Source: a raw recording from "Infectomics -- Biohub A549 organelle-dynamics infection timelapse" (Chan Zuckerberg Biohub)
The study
Live A549 human lung adenocarcinoma cells are filmed on Mantis, a label-free and light-sheet microscope, to build a collection on organelle dynamics with and without flavivirus. With this marker there are 9 uninfected fields (well A2) and 45 Zika fields (MOI 5, five wells).

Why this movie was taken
It is one uninfected control field, with no virus or vehicle added, for comparison with the Zika wells; it was not chosen for any event. Left: fluorescence, green = SEC61B (endoplasmic reticulum), magenta = pAL17 (viral infection reporter). From general knowledge, not the record, such sensors are anchored in the ER and enter the nucleus once the viral protease cuts them. Right: label-free phase, one plane. 57 frames, 30 min apart, 5 to 33 h after the other wells were infected (taking the archive's time as the first frame); 0.260 µm per pixel. Nine frames are empty and black. Fluorescence is a projection that may miss part of the cell depth, with gamma 0.7 and fixed contrast; bright parts can saturate. Bleaching, drift and focus are uncorrected. Fields of this well may overlap.

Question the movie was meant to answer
Without virus, how do the ER marker, the reporter's location and brightness, and the cells' shape and number behave over this period, as a baseline for the infected wells?

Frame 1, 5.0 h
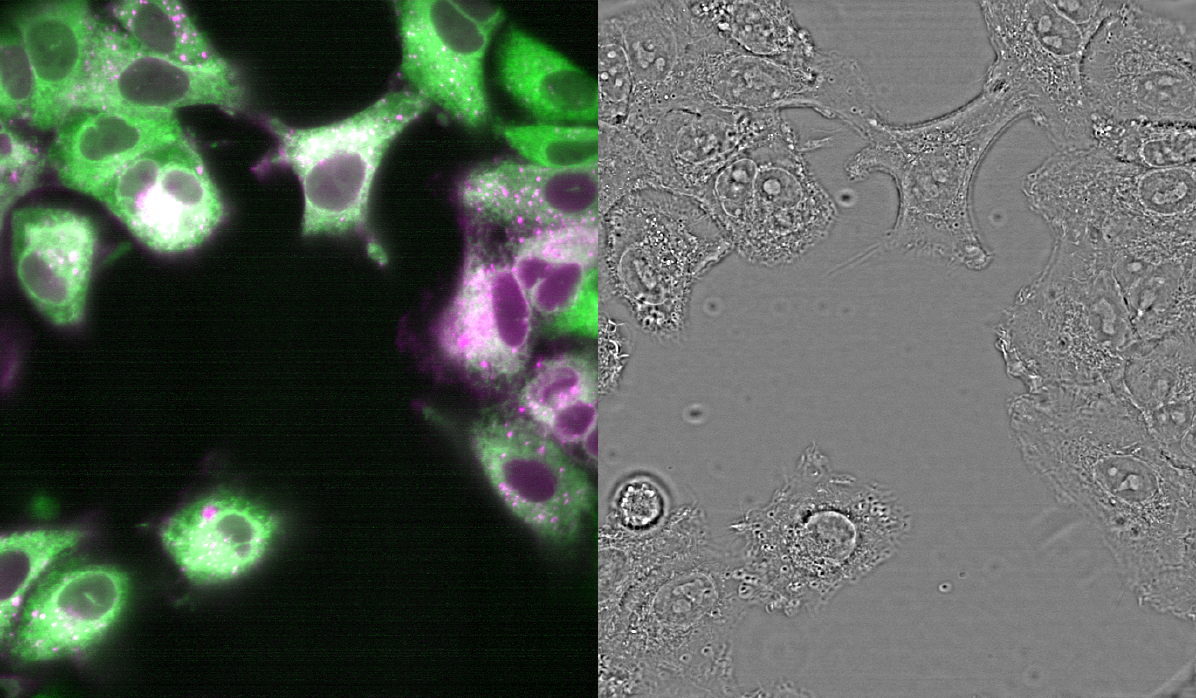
These A549 cells, an alveolar-type carcinoma line, grow as adherent, motile epithelial islands. SEC61B belongs to the translocon that threads new proteins into the ER, so it outlines the ER and the continuous nuclear envelope. Flaviviruses replicate on remodelled ER membranes. Sensors like pAL17 are generally ER-anchored until viral protease frees a fragment to enter the nucleus. With no virus here, the field tests how much ER change, nuclear signal, movement, division and death occurs anyway.

The cells are spread and mostly look healthy, with intact nuclei and visible nucleoli in phase. Islands border open substrate, and one cell stretches between two of them on concave, adherent edges. SEC61B fills the perinuclear cytoplasm and rims nuclei, but its level varies between cells. pAL17 varies even more: it forms puncta, possibly lysosomes or aggregates, and reaches thin margins where SEC61B is weak, so it does not simply mirror the ER. Several nuclei in the right-hand island already carry diffuse pAL17 signal, dimmer than their cytoplasm. Without virus, this could be leaked or host-cleaved reporter, or projected out-of-focus light.

One bright mass saturates beside two adjacent nuclei, in either a binucleate cell or two overlapping cells. A small, round, refractile cell with little fluorescence is probably dying or detached, though mitosis cannot be excluded.

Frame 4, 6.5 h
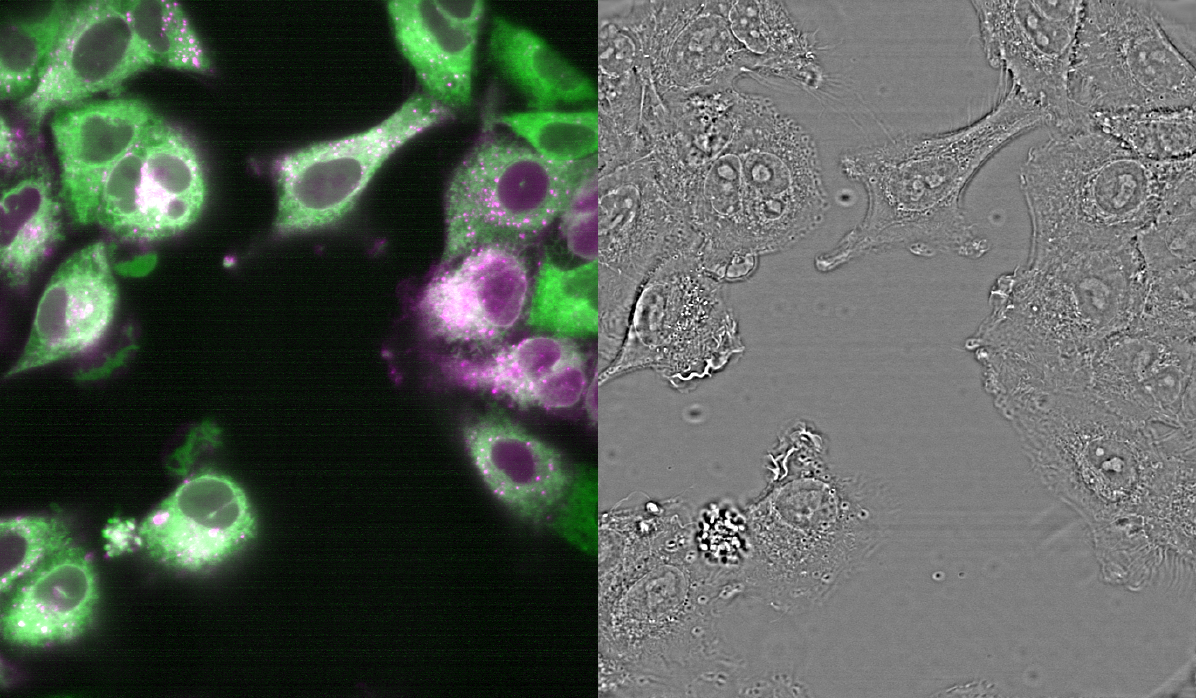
Without virus, these cells are already crawling, ruffling and occasionally dying. The small round cell broke into a cluster of refractile, marker-bearing fragments by 6.0 h, after staying round at 5.5 h. This favours apoptosis over the mitosis left open earlier.

The bridging cell lost its link to the left-hand island between 5.5 and 6.0 h. It then narrowed toward its remaining attachment, probably by actomyosin contraction after adhesions released, and trails a thin process. Elsewhere, cells raised phase-bright ruffles at free edges by 6.5 h. Detached-looking patches of SEC61B-channel signal match some ruffles, but ER rarely fills such folds, so soluble tag or spillover is a likelier source than ER remodelling.

The paired nuclei stayed together around a shared bright mass, supporting one binucleate cell. A small SEC61B-rimmed compartment nearby may be a micronucleus, or a vacuole. Diffuse nuclear pAL17 persists in the right-hand island and also marks a lobed nucleus at the left margin. It stays below the level in the surrounding cytoplasm and stands out mainly because SEC61B is excluded from the nucleus, so a faint nuclear signal of this kind is not the accumulation expected from viral cleavage.

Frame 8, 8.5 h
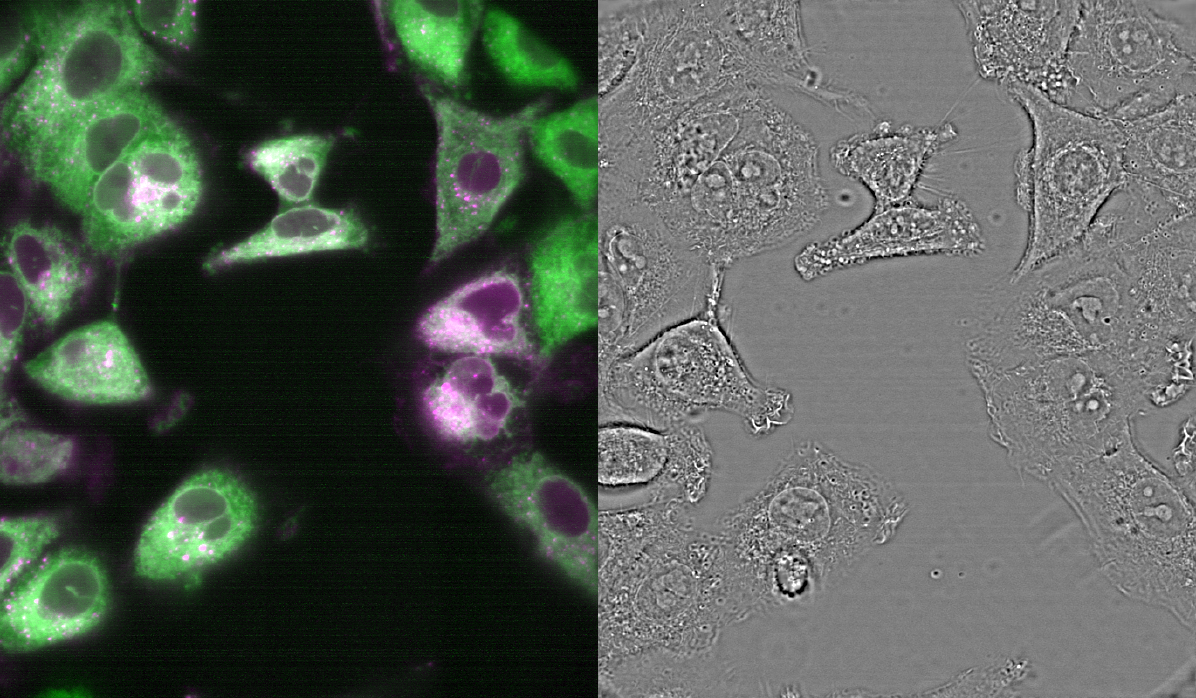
The bridging cell completed nuclear division within about an hour, confirming that this uninfected field contains proliferating cells. Its smooth, intact nucleus at 7.0 h gave way by 7.5 h to an irregular SEC61B-poor clearing, where condensed chromosomes probably excluded ER after nuclear envelope breakdown. It stayed angular and attached rather than rounding fully, lost its right-hand attachment by 8.0 h, and became two daughters joined by a narrow neck. By 8.5 h SEC61B rims enclose their nuclei, as ER membranes rebuild the envelopes. The upper daughter's nucleus is lobed or fragmented, suggesting incomplete nuclear fusion or missegregation; abscission is not resolved.

The apoptotic fragments moved against the neighbouring cell by 7.0 h, then compacted into a round body that stayed with it. Engulfment is plausible, but one phase plane cannot exclude surface attachment.

The binucleate cell keeps its paired nuclei and small compartment. Nuclear pAL17 persists in the right-hand island, so it is not a transient feature of these cells.

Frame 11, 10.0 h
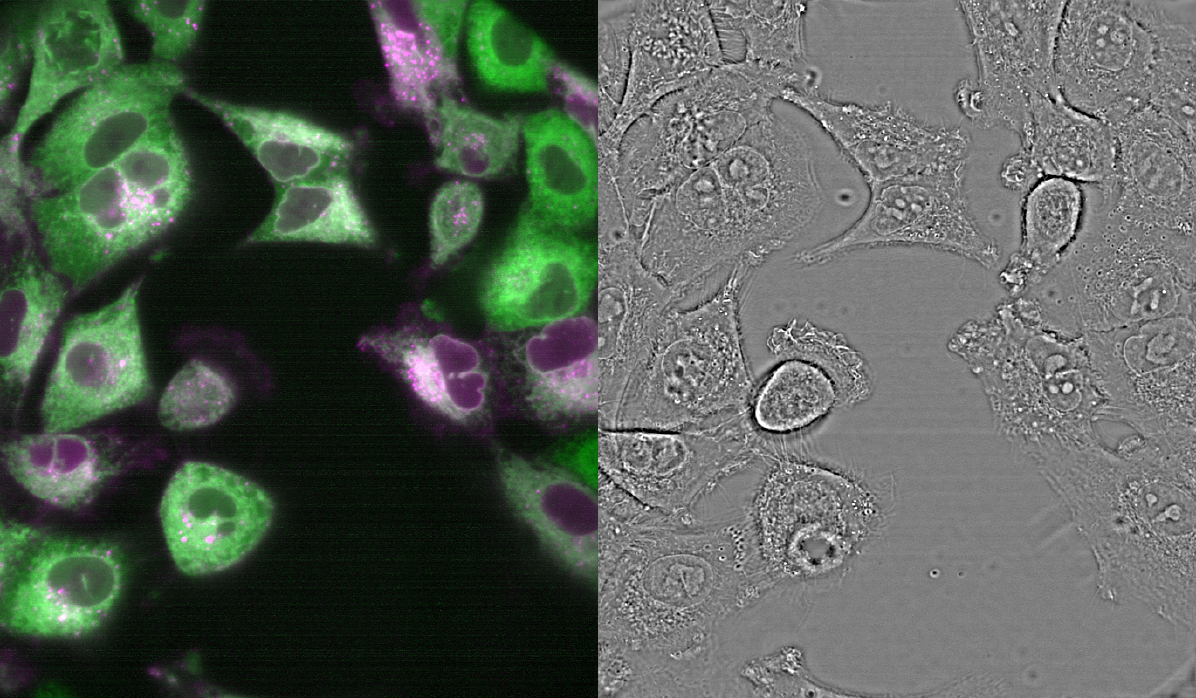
A second cell has divided, at the upper edge of the right-hand island. It was spread with an intact nucleus at 8.5 h and appears as two rounded, blebbing daughters by 9.5 h. At 10.0 h the upper daughter has respread while the lower remains compact. The mother's nuclear pAL17 is not evident in the 9.5 h daughters but is faintly visible again in the upper one. This probably reflects soluble reporter mixing at envelope breakdown and then returning, though rounding also blurs nuclear contrast. A spread cell in the upper left is probably entering mitosis too: its smooth nucleus at 9.5 h is a ragged SEC61B-poor clearing by 10.0 h, as it draws in on retraction fibres.

The earlier daughters spread, and the upper one reached the left-hand island by 9.5 h. Its nucleus now looks single and lobed, weakening the fragmentation reading. The two lie side by side; abscission remains unresolved.

The tall, phase-bright cell from the left margin migrated into open space behind a ruffling lamella, so rounding does not mean death here. The apoptotic body now lies within its neighbour's outline inside a ring-like boundary, as either an engulfed body or one pressed onto the cell surface would.

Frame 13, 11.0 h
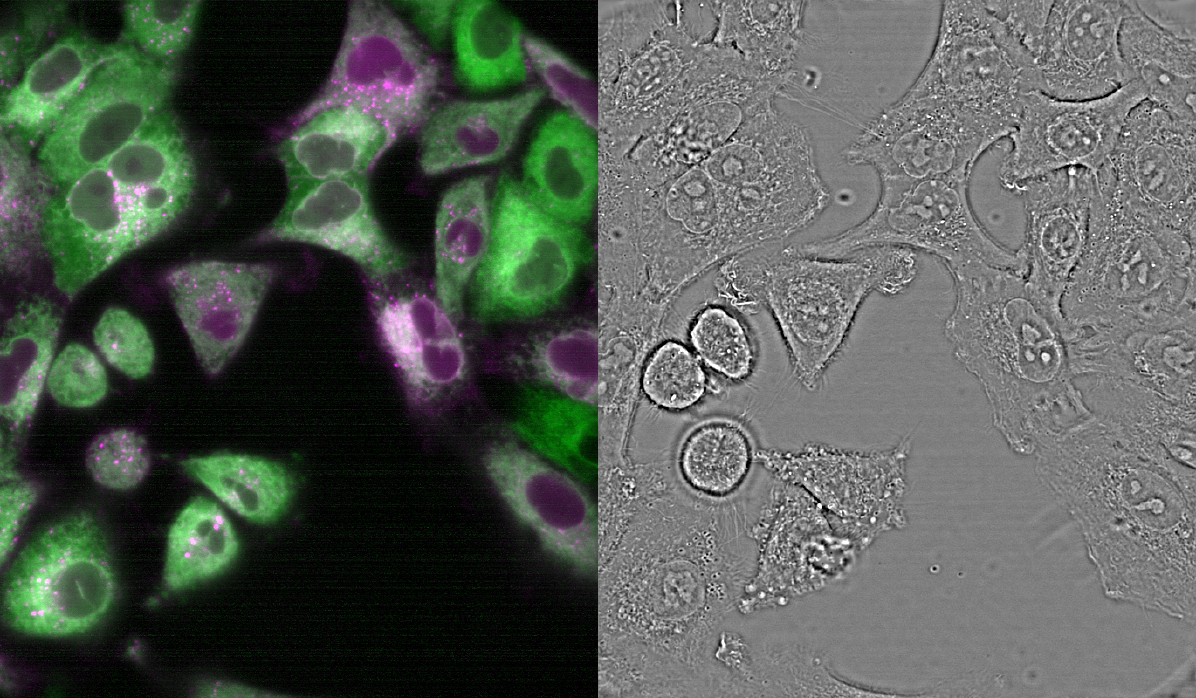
A burst of mitosis is adding cells to this uninfected field. The cell carrying the apoptotic body rounded by 10.5 h around a SEC61B-poor central band, probably chromosomes excluding ER, and was two respreading daughters by 11.0 h. The body appears as a crescent at the rounded cell's rim and then lies over the lower daughter, so it did not prevent division; one phase plane cannot say whether it is inside that daughter or on its surface. The left-hand island's edge cell went from spread at 10.0 h to rounded, then to two compact daughters by 11.0 h. The upper-left cell with the ragged clearing narrowed to a tethered, compact form at 10.5 h and has a SEC61B-rimmed nucleus again by 11.0 h. It has probably divided too, although a sister is not resolved.

Below the edge-cell daughters, the cell with the lobed pAL17 nucleus rounded and lost nuclear contrast. It may be entering mitosis, but rounding alone can hide a nucleus: the migrating cell's nuclear pAL17 became clear only as it flattened. The second division's lower daughter has also respread with nuclear pAL17, consistent with its return in both daughters.

The first daughter pair released its tail from the left-hand island by 11.0 h, leaving thin retraction fibres, and now contacts the right-hand island.

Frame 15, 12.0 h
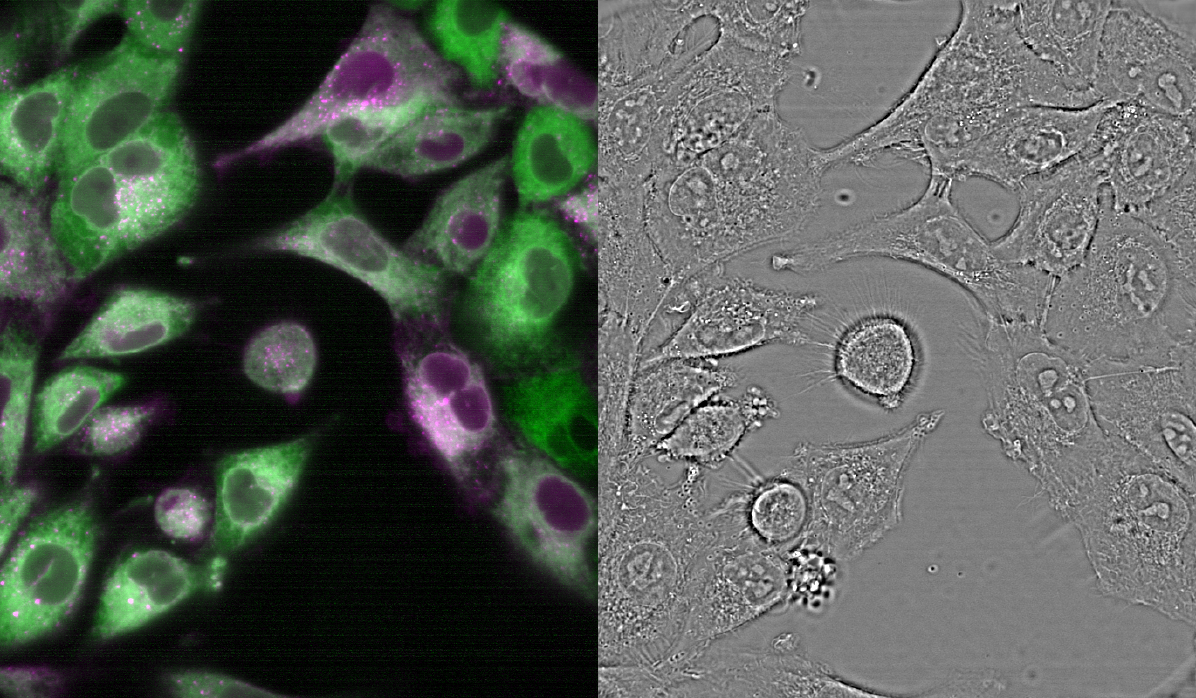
The burst of mitosis continues, and the rounded cell with the lobed pAL17 nucleus is confirmed as part of it. It became two round daughters by 11.5 h; one is now flattening with blebs while the other stays compact. The migrating cell kept its nuclear pAL17 at 11.5 h, then rounded within 30 min and lost that contrast, leaving retraction fibres. It is probably entering mitosis, with envelope breakdown releasing reporter, although rounding alone could hide a nucleus.

The left-hand edge cell's daughters have respread with SEC61B-rimmed nuclei. The apoptotic body's neighbours now have larger, smoother nuclei, consistent with envelope expansion after division. The body itself projects beyond the lower daughter's edge from 11.5 h as a cluster of SEC61B-bearing fragments. That favours attachment to the cell surface over engulfment, although expulsion of an engulfed body is not excluded.

The first daughter pair pulled apart, leaving a thin SEC61B-bearing strand that may be a persistent bridge. Above them, a pAL17-rich cell extended a process that reaches the left-hand island.

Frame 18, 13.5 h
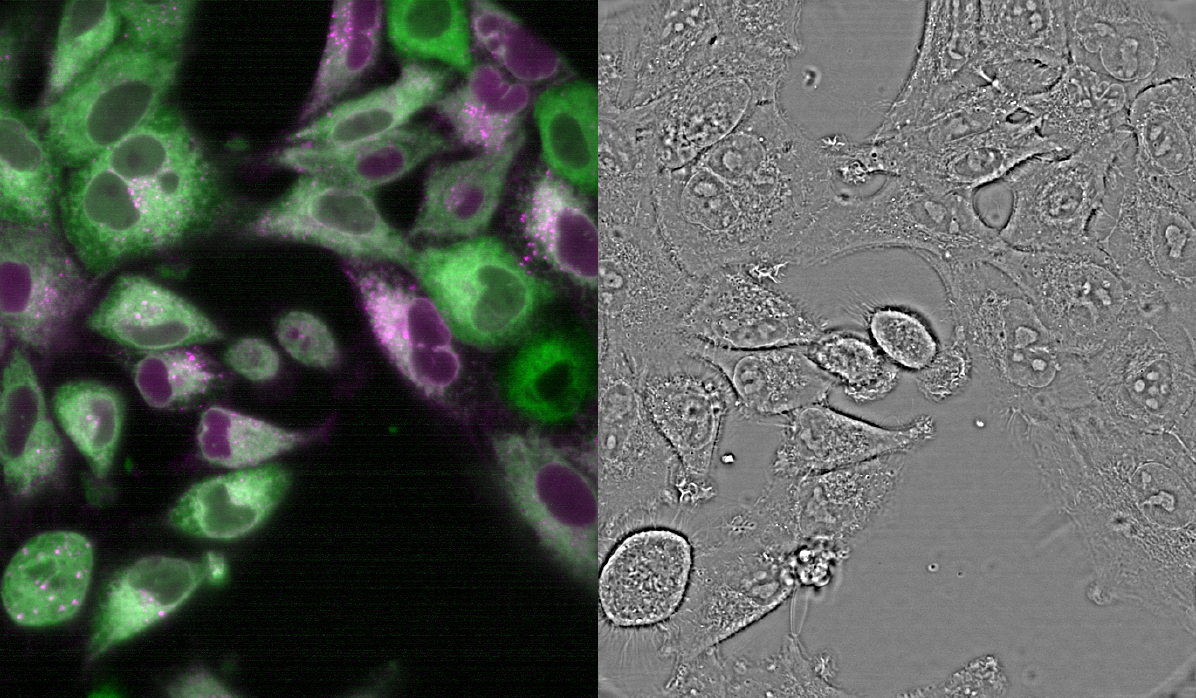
Division keeps adding cells, and nuclear pAL17 contrast is lost and regained with it. The migrating cell's suspected mitosis is confirmed: it was two round daughters by 12.5 h. They remain compact at 13.5 h, when one shows patches where pAL17 outweighs SEC61B. These may be a re-forming nucleus that excludes ER, because the pAL17 signal itself is no stronger there than around it. The pAL17-rich cell above withdrew its process and rounded by 12.5 h, with puncta but no clear nuclear signal. By 13.0 h two cells had replaced it, and both now have irregular pAL17-positive nuclei, probably after reporter mixed at mitosis and returned.

Rounding is not always mitotic. The compact daughter of the lobed-nucleus cell had spread with nuclear pAL17 by 12.5 h, contracted at 13.0 h while part of that nuclear signal stayed visible, then respread undivided. By contrast, the large lower-left cell rounded within 30 min and lost its nuclear outline, so it is probably entering mitosis.

The central cell's leading edge now appears to meet the left-hand island, narrowing the gap. The binucleate cell's small compartment persists.

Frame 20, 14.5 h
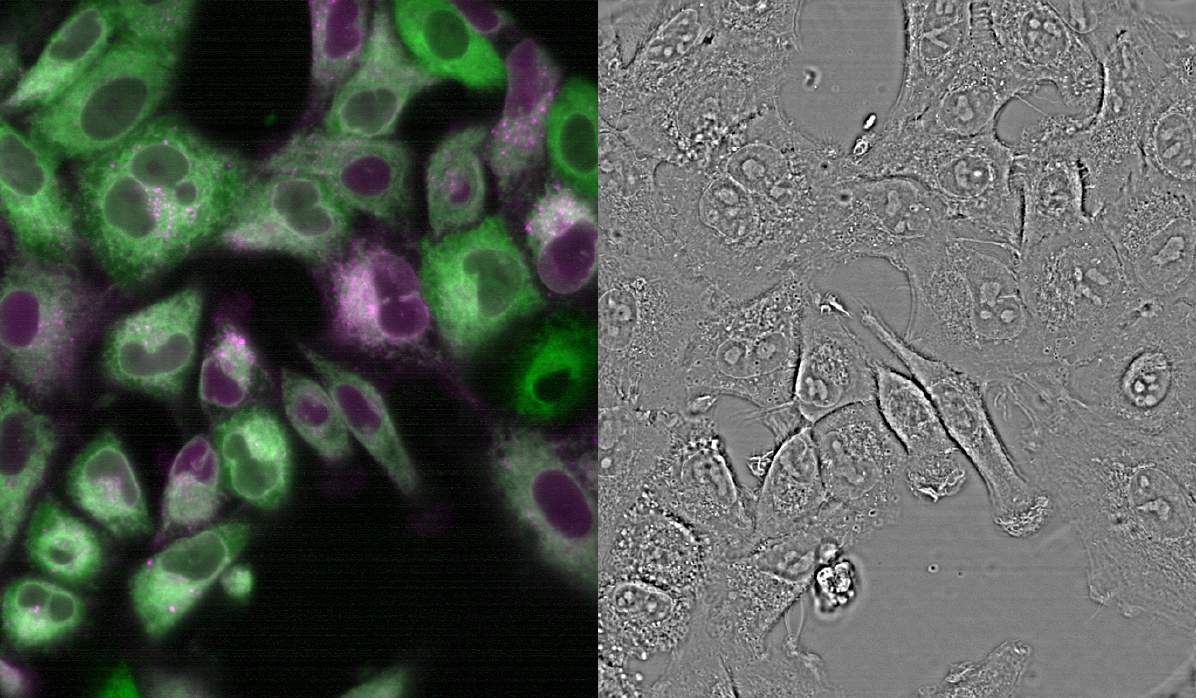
The lower-left cell completed its suspected mitosis: within 30 min of its rounded stage it was two daughters, and by 14.5 h both are flattening with SEC61B-bounded nuclei. Its scattered pAL17 puncta were shared between them and now lie mostly near the nuclei, as expected if puncta are organelles regathering as microtubules reorganise. The lower daughter has two nuclear profiles, either a lobed nucleus or incomplete fusion after division; the upper has one small clearing.

The migrating cell's daughters spread one after the other, elongating side by side with ruffling fronts toward open substrate. Both now have nuclear pAL17, supporting re-import. The lobed-nucleus cell's daughter withdrew its long process by 14.0 h and reoriented; SEC61B-lined folds cross its pAL17-positive nucleus.

The apoptotic body separated from its neighbour's SEC61B-labelled cytoplasm by 14.0 h, further favouring surface attachment over engulfment. At the right, a SEC61B-bright cell's nucleus became smaller and more contrasted in phase, possibly prophase or early pyknosis.

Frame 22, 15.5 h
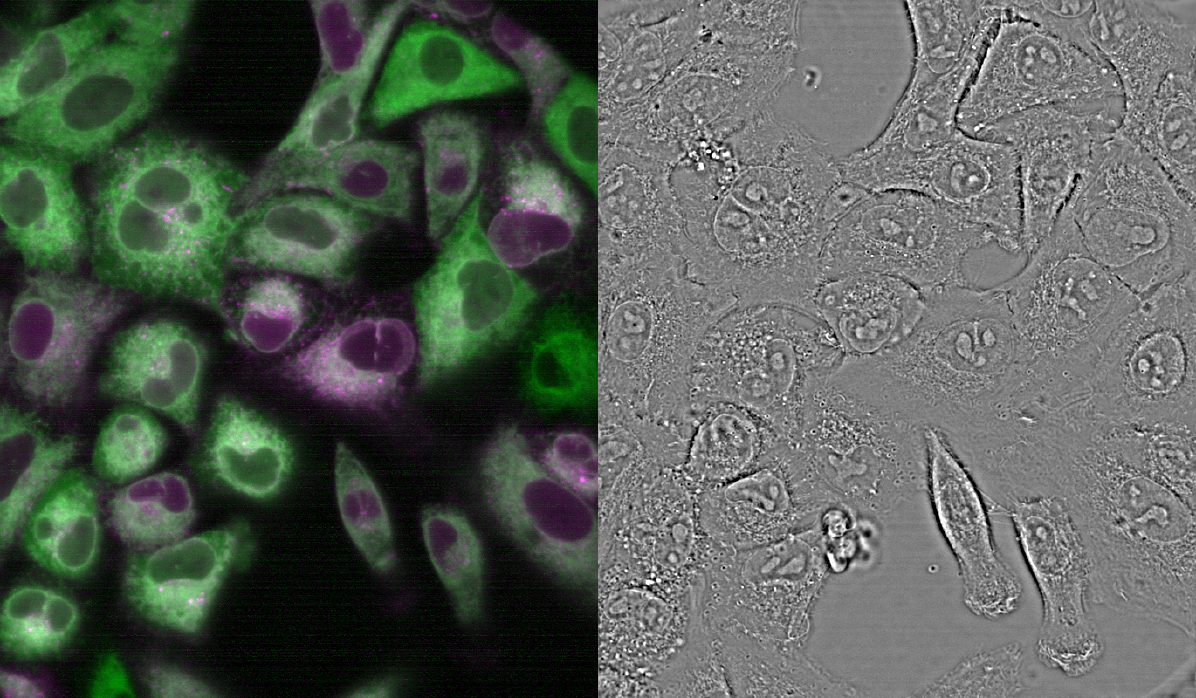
One division completes at the right edge this hour, while motility dominates the rest of the uninfected field. A blebbing, rounded pAL17-bearing cell appeared at the right margin at 15.0 h beside the large pAL17 cell and had spread with a small, lobed pAL17-positive nucleus by 15.5 h. It is a newborn daughter: an overlapping field of the same well shows its mother spread with one nucleus at 14.5 h and as two blebbing daughters by 15.0 h.

The migrating cell's two daughters move into open substrate behind ruffling fronts. The right-hand one was stretched at 15.0 h by a long tail reaching back toward the pAL17-rich cells, and by 15.5 h had released it and shortened, probably as rear adhesions failed under actomyosin tension. One small pAL17-rich cell moved up and spread against the central cell, helping close the gap between islands.

The SEC61B-bright cell's small nucleus stays intact with visible nucleoli, weakening both prophase and early pyknosis. A left-hand cell rounded by 15.5 h and its nuclear clearing shrank, which may be contraction or early mitosis.

The apoptotic body looks dim for SEC61B while its phase-dense clump is unchanged, so a shift in height or focus is a likelier reason than degradation.

